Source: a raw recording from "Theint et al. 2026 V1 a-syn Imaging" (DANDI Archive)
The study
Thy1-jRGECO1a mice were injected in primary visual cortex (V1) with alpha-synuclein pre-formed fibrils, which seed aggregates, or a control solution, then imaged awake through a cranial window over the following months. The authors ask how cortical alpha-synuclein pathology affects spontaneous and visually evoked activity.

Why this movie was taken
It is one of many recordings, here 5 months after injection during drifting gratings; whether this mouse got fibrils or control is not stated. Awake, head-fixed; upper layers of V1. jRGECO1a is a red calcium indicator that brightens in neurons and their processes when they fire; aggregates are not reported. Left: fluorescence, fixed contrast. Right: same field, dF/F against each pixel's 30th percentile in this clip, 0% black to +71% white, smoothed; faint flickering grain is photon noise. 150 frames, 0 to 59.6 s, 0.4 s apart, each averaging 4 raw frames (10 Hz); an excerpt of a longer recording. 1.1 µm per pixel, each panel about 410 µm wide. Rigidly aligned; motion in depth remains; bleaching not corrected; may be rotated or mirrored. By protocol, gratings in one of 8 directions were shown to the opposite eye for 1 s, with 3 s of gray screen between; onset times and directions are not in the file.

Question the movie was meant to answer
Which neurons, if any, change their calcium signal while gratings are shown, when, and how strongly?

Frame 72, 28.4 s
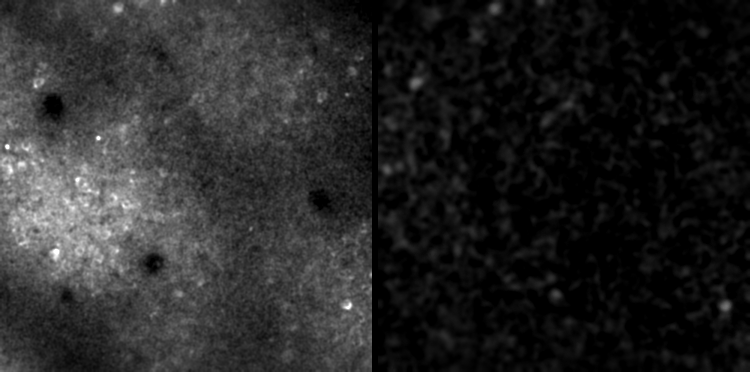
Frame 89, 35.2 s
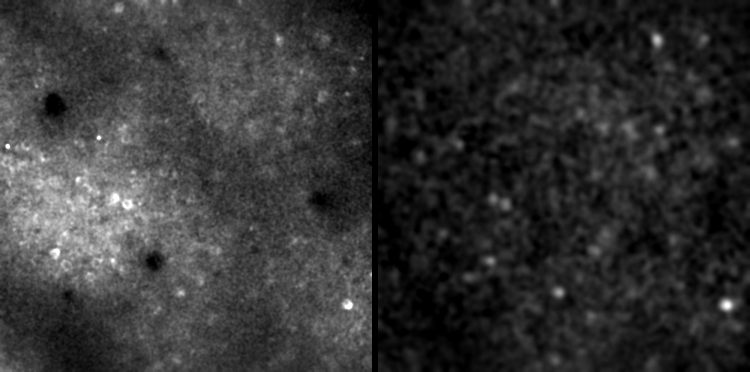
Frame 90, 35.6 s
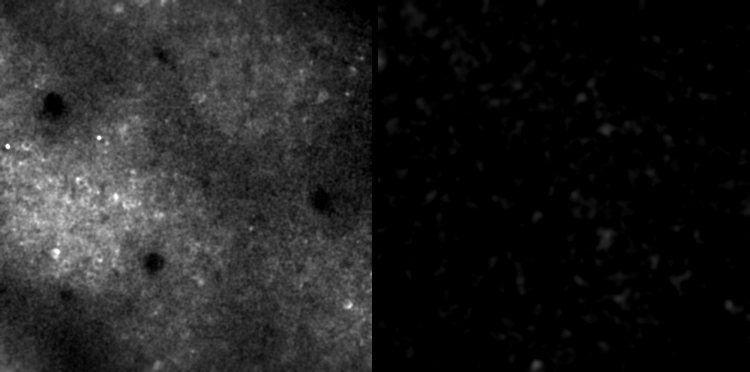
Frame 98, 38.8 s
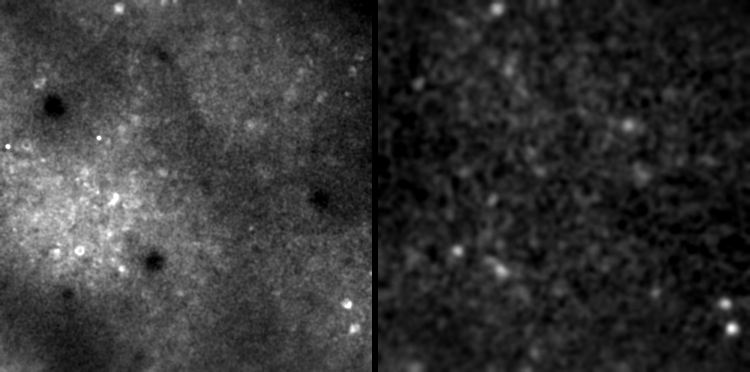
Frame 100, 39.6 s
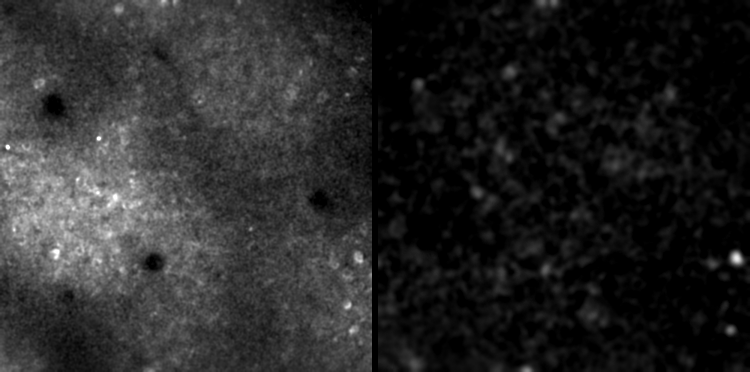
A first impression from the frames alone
A patch neuron may be the best single-cell candidate for a grating response, better than the repeatedly firing far-edge neuron. Seen in frames and notes: what looks like the same soma position is raised at 23.6 s, weakly at 27.2 s, at 35.2 and 38.8 s, strongly at 46.8-48.0 s, at 51.2 s, and again at 54.4-56.0 s. It was also raised earlier, at 1.6 s. The successive starts from 23.6 s are about 3.6, 8, 3.6, 8, 4.4 and 3.2 s apart, close to one or two 4 s stimulus cycles, and nearly all fall within about half a second of a field-wide neuropil swell. The notes treated these as separate turns by patch cells and the summary singles out the far-edge neuron, whose timing fits worse. Inference: a neuron that joins many swells but skips some, and varies in strength, is what a broadly direction-tuned visual cell would do. It also appears stronger late in the clip. The plane shift at 46.8-48.8 s may inflate that bout, and neuropil contamination may contribute to the weak ones.

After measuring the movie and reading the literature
One visual neuron may follow the grating cycle
One nerve cell in the bright patch brightens repeatedly at about the 4-second pace of the visual stimulus, but so do other cells and the tissue around it, and it does no better than the far-edge cell, so one minute of video without a stimulus log cannot show that it is a tuned visual cell.

Untested first: there is no stimulus log, so alignment to grating onset and direction tuning cannot be measured, and about 15 cycles cover eight directions less than twice. Two tests went against the single-cell claim: after regressing out ring, field and a focus index the soma is no longer rhythmic (p=0.16 and 0.40), and it fails false-discovery control, ranking 11th of 150 ROIs.

What is seen: one soma at (115,199) brightens repeatedly; 16 of 18 event frames centre on it, and the other two are dominated by a neighbouring ring cell. After ring subtraction it rises weakly early, +33% at 19.6 s, +58% at 47.2 s, then often. Of the reader's seven bouts, five lie within 0.5 s of a field swell, more than chance (p=0.005) but not nearly all.

Its strongest short rhythm is 4.05 s: p=0.005 overall and 0.0025 before the big 46.8 s bout, though the first half alone gives 0.09 and the rhythm explains only 14.5% of variance.

The field shares this rhythm in 4 of 4 grating movies and 0 of 2 spontaneous ones. Active ROIs are rhythmic in 20-42% of 150 per grating movie against 3-5% in spontaneous movies; cell-free spots in 7-22 of 100 against 1-2 of 100. Grating locking of the field is thus very likely, by period and not by measured onset. Against it, the mean over ROIs is not rhythmic in two grating movies, and is nominally so in one spontaneous movie.

For the soma, contamination alone is unlikely: its amplitude exceeds all 60 cell-free patch spots and survives ring and field regression. Stimulus-locked movement is not excluded: focus is 4 s periodic, and bright puncta anticorrelate with the soma.

It is not better than the edge cell. The bootstrap difference is centred on zero, interval -0.20 to +0.19.

Could processing have produced it? Rigid alignment, four-frame averaging and percentile scaling were applied in the same way to the spontaneous movies, which lack the field rhythm, so processing alone is unlikely. But uncorrected depth motion, display clipping at 0 and 71%, saturation of this soma, and choosing one 60 s excerpt can distort amplitude, and the late strengthening in particular.

Nearest known work is PMC6181368, tuned grating responses in Thy1-jRGECO1a V1 cells; PMC5519560 shows neuropil more reliable than somata. The source paper could not be opened. Nothing general is left as new: this is a candidate cell for checking against the log.

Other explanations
1. Neuropil contamination alone, about 15%. For: similar phase (soma 2.7 s, field 2.9 s); cell-free patch spots rhythmic in 7 of 60, 15-18 of 60 and 10 of 40 in earlier random draws. Against: amplitude above all 60 spots, and survival of ring and field regression.
2. Stimulus-locked motion or depth shift, about 20%. For: focus index 4 s periodic (p<0.001; p=0.02 on non-cell pixels); regressing it out removes significance; two bright puncta dim after 46.8 s (1.715 to 1.648; 1.614 to 1.575), one is weakly periodic (p=0.048), and they anticorrelate with the soma (-0.38, -0.20). Against: non-cell focus index correlates only -0.15 with the soma; rhythm present before 46.4 s. The focus index may contain real response, so this test cannot separate the two. No z-stack is available.
3. Far-edge neuron better: a tie. Edge R2 13.0%, p=0.0065, larger amplitude (7.1%), survives all regressors (p=0.02); but its phase drifts from 1.58 to 2.31 s and its second half is p=0.08.
4. Chance or spontaneous bursting, about 10%: chosen after looking; fails false-discovery control.

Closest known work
Nearest: PMC6181368 (opened at passages). Thy1-jRGECO1a mice, V1 layer 2/3, gratings in eight directions; subsets of cells show tuned responses, 52% detected as responsive in the GP lines. Same indicator and area; differs in anesthesia, known stimulus times and no fibril question.
PMC5519560 (opened at passages): V1 layer 2/3 moving gratings; neuropil responses are more reliable than those of adjacent somata. Differs in indicator (OGB, GCaMP6s).
PMC8643497 (opened at passages): striatal fibril injection, awake calcium imaging in somatosensory cortex; no gratings in the passages read.
PMC12324519: source, could not be opened.
Left as new: nothing general; only the identity of one candidate cell in this recording.

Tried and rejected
Several adjacent cells: rejected apart from the ring cell near 35.2 s. Soma as uniquely best: rejected (10 of 150 ROIs have lower p; tie with edge cell). The ring neighbour at (127,204) as a rhythmic cell: p=0.18 after ring regression, but 0.02-0.03 when focus is added, so unresolved. Puncta as depth markers: only weakly informative. Positive cycles (soma 15 of 15, edge 12 of 15, field 13 of 15) use a phase fitted in-sample, so are descriptive; the soma exceeds 5% in 8 of 15. Ranking script failed once, rerun as a check. Could not run: full-recording fold, stimulus alignment, tuning curve.

